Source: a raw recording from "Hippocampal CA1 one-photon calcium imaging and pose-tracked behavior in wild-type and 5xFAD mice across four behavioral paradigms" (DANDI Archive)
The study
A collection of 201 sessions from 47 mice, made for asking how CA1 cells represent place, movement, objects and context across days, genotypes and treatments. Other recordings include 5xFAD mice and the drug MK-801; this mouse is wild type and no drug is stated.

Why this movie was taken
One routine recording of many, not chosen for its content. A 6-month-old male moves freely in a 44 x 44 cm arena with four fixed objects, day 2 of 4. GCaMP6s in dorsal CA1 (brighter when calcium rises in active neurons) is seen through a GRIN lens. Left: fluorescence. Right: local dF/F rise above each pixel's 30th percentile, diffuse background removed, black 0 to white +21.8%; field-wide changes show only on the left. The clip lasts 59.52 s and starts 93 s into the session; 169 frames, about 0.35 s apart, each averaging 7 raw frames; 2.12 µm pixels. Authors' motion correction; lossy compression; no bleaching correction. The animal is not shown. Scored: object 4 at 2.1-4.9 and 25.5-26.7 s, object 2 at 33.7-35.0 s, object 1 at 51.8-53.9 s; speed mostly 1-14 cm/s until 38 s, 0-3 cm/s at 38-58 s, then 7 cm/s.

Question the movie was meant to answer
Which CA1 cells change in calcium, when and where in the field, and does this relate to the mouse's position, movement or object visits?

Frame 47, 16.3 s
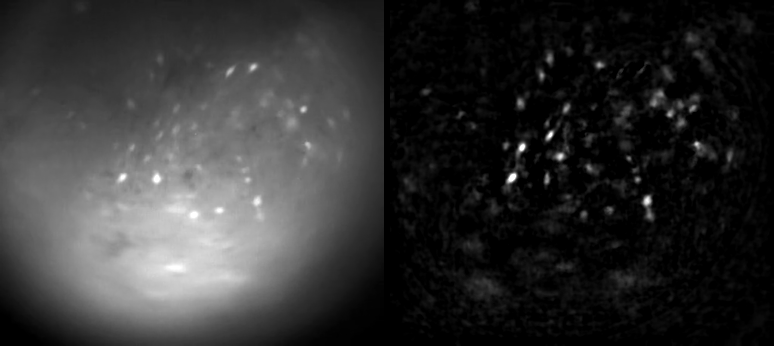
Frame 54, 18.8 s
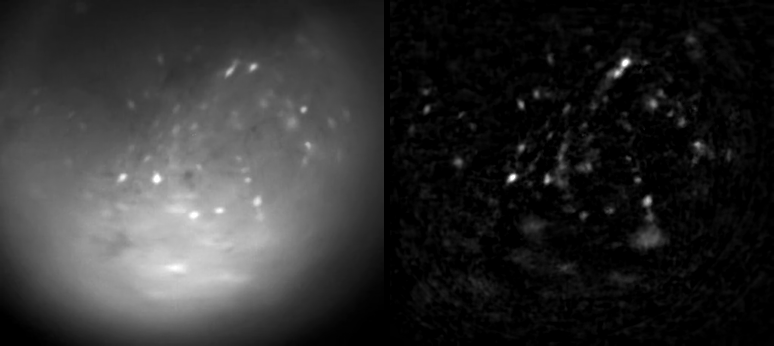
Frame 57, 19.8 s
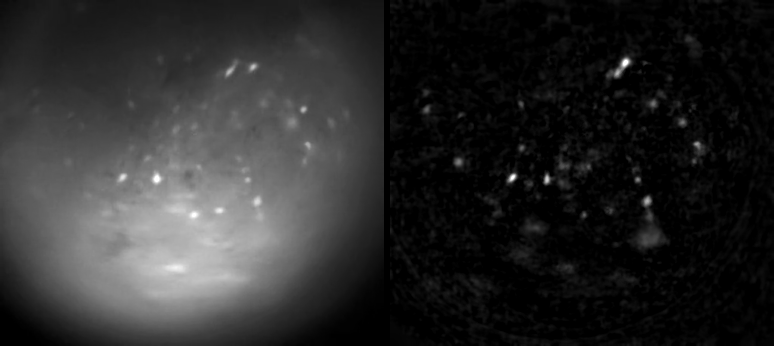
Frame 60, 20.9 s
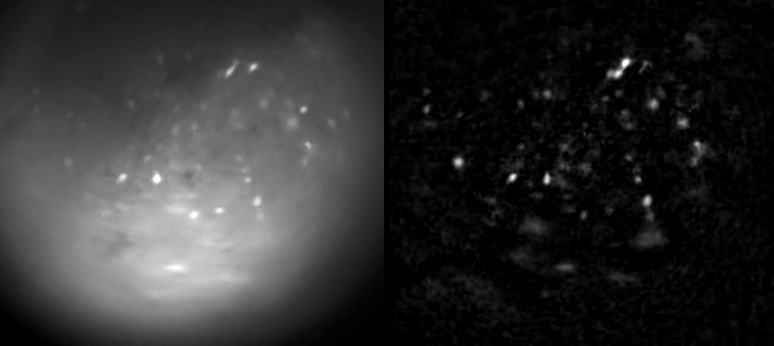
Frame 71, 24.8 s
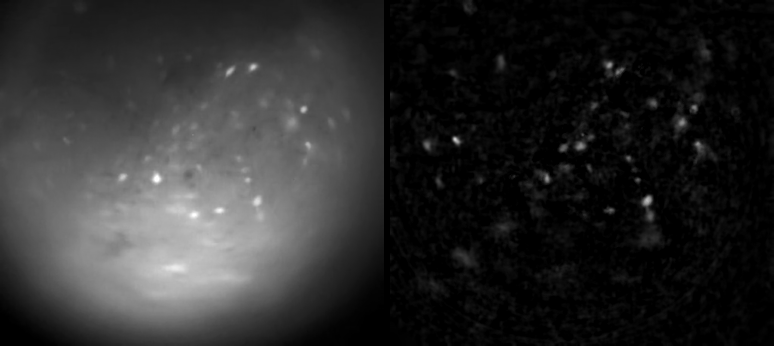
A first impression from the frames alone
A set of about six to eight neurons lights up together near 16-17 s, partly near 37-38 s and again near 57-58 s. Seen: at 17.0 s the active spots include the upper soma of the later cluster, the spot at the far end of its thin process, a band soma to its left, a soma higher on the left, two top-edge somata and the right-hand neuron. At 57.7-58.1 s nearly the same layout returns. A weaker version, strongest in the upper soma and with the right-hand neuron only weakly raised, is present at 37.2-38.3 s. The right-hand neuron brightens last in the first and last episodes. The earlier notes described single cells returning, not a joint pattern. Inference: one hippocampal ensemble may be re-entered when the mouse returns to the same place, heading or state. The roughly 20 s spacing may simply be the time of a loop through the arena. A returning focal plane is the main alternative, because it would sharpen the same in-focus cells together.

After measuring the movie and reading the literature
Same hippocampal cells return together within a minute
In one mouse exploring a box, a pattern of hippocampal activity seen at about 16-17 s came back at 37-38 s, and a few of its cells lit up together again near 58 s; whether this reflects the mouse's place, heading or movement could not be tested because its position is not available.

The decisive test, overlaying position and heading, could not be run because coordinates are not supplied. The three-way version of the claim has mixed statistics.

The first reader saw about seven CA1 cells light up together at 16-17 s, weakly at 37-38 s and again at 57-58 s. The spots are real: 7 of 7, 5 of 7 and 6 of 7 exceed 35% of their own maximum in the three episodes, 4 of 7 in all three, measured on the raw left panel. Two of the seven may be one cell, linked by a visible process.

The solid result differs from the reader's emphasis. The best match is the first with the second episode: pattern correlation 0.64 across 77 regions, equally high without the seven cells. Many of the 19 shared regions follow field brightness, but among 47 brightness-independent regions 6 are shared where 2.1 are expected, and the match holds in 12 of 12 variants of a null that keeps global modes in place.

The third episode is a partial return. Raw correlations are 0.09 and 0.15, shared counts are at chance, and the first-third correlation turns negative without the seven cells. In its favour, a blind search over all triples lands near the three times in 12 of 12 variants, and with brightness, focus and shift removed 5 of 6 are significant; for the raw data only 3 of 6 are. High-pass or removal of speed picks other triples.

A returning focal plane is unlikely for the first two: residual shift is at most 0.11 px, and 25 frames matched to the second episode in brightness and focus lack the pattern. Matched frames are too few for the other two.

Cause is untested. The matched episodes border the only two centre visits and the two fastest bins. Brightness tracks speed at r 0.92 and removing both halves the match, so movement state contributes. Yet other fast stretches at 6-9, 20-23, 28-31 and 32-35 s give r at most 0.17 to the first, so speed alone is not enough. Overlapping place, heading or movement tuning is the simplest inference.

Frames average 0.35 s, so 'together' means within seconds, not synchrony. A similar rise order across episodes is not significant.

The nearest paper opened, PMC8775446, already shows CA1 cells firing again on repeated visits with position known. What is left is one instance, in one mouse, without position: ordinary, and checkable against the archive's tracking.

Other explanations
1. Running or arousal state alone. About 20% for the first-second match. For: field brightness follows smoothed speed at r 0.92; removing speed, brightness and time lowers e1-e2 from 0.64 to 0.33 and e2-e3 to 0.05; raw similarity to e1 follows smoothed speed at r 0.72. Against: of six other fast stretches measured besides the two matched ones, five give r <=0.17 to e1 and low member activity (6-8.9, 20-22.9, 28-30.9, 32-34.9 s, and 58-59 s for r only); 10-13.9 s gives 0.43 but runs into e1 itself.
2. Returning focal plane, brightness or shift. About 8%. Against: residual shift <=0.11 px; focus quantile 0.58, 0.49 and 0.06 in the three episodes; 25 frames matched to e2 in brightness and focus have member z -0.41, maximum -0.18, versus 1.15 at e2; brightness-independent regions repeat the first-second match. Limits: only 5 frames match e1 and 2 match e3; a global mode does drive slow right-hand regions and can by itself yield the raw triple value (p 0.325).
3. Chance overlap plus post-hoc selection. About 7% for e1-e2; about 45% for e3, where counts are at chance.
4. Neuropil or process cross-talk. Probable between 11 and 35; unlikely for spots 100 or more µm apart.

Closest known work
Nearest, PMC8775446 (opened, passages): CA1 miniscope in mice on a circular track; place cells scored over repeated visits and population activity recovers track geometry. Same: repeated co-activation of CA1 cells in freely moving mice. Differs: position known, many visits, whole-session statistics. Left as new: only this instance, without position.
PMC12933062 (opened, passages): two-photon CA1 in open fields; cells with similar place fields are scattered, which fits a co-active set spread over the field. Differs: anatomy, not pattern return.
PMC9065029 (opened, passages): miniscope CA1 context maps, split-half reliability and population-vector similarity. Differs: rate maps across days.
PMC12517686 (opened, passages): synchronous CA1 ensembles of about 25 ms in novel exploration. Differs: voltage imaging, far faster.
PMC12040320 (abstract only): place field repetition in rat CA1. Differs: maze.

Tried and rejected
A check failed (library argument), rerun as 7; a check failed (no matched frames), rerun as 27. Independent circular shifts are lenient because they break shared slow modes, so a check added a null that keeps brightness, focus and shift modes in place: it keeps the first-second match and weakens the raw triple. Leave-one-out: e1-e2 0.64-0.66, e1-e3 0.03-0.08, no single member decisive. Position, heading and source-separated traces could not be tested. Averaging: 7 raw frames per frame (0.35 s) can make cells firing in succession look simultaneous, so 'together' means within about 1-3 s, not synchrony. The right panel's 30th-percentile baseline and 50 px median are avoided by measuring on the left panel, though spots were detected on the right. A one-minute excerpt of a ten-minute session cannot show how often the pattern returns.

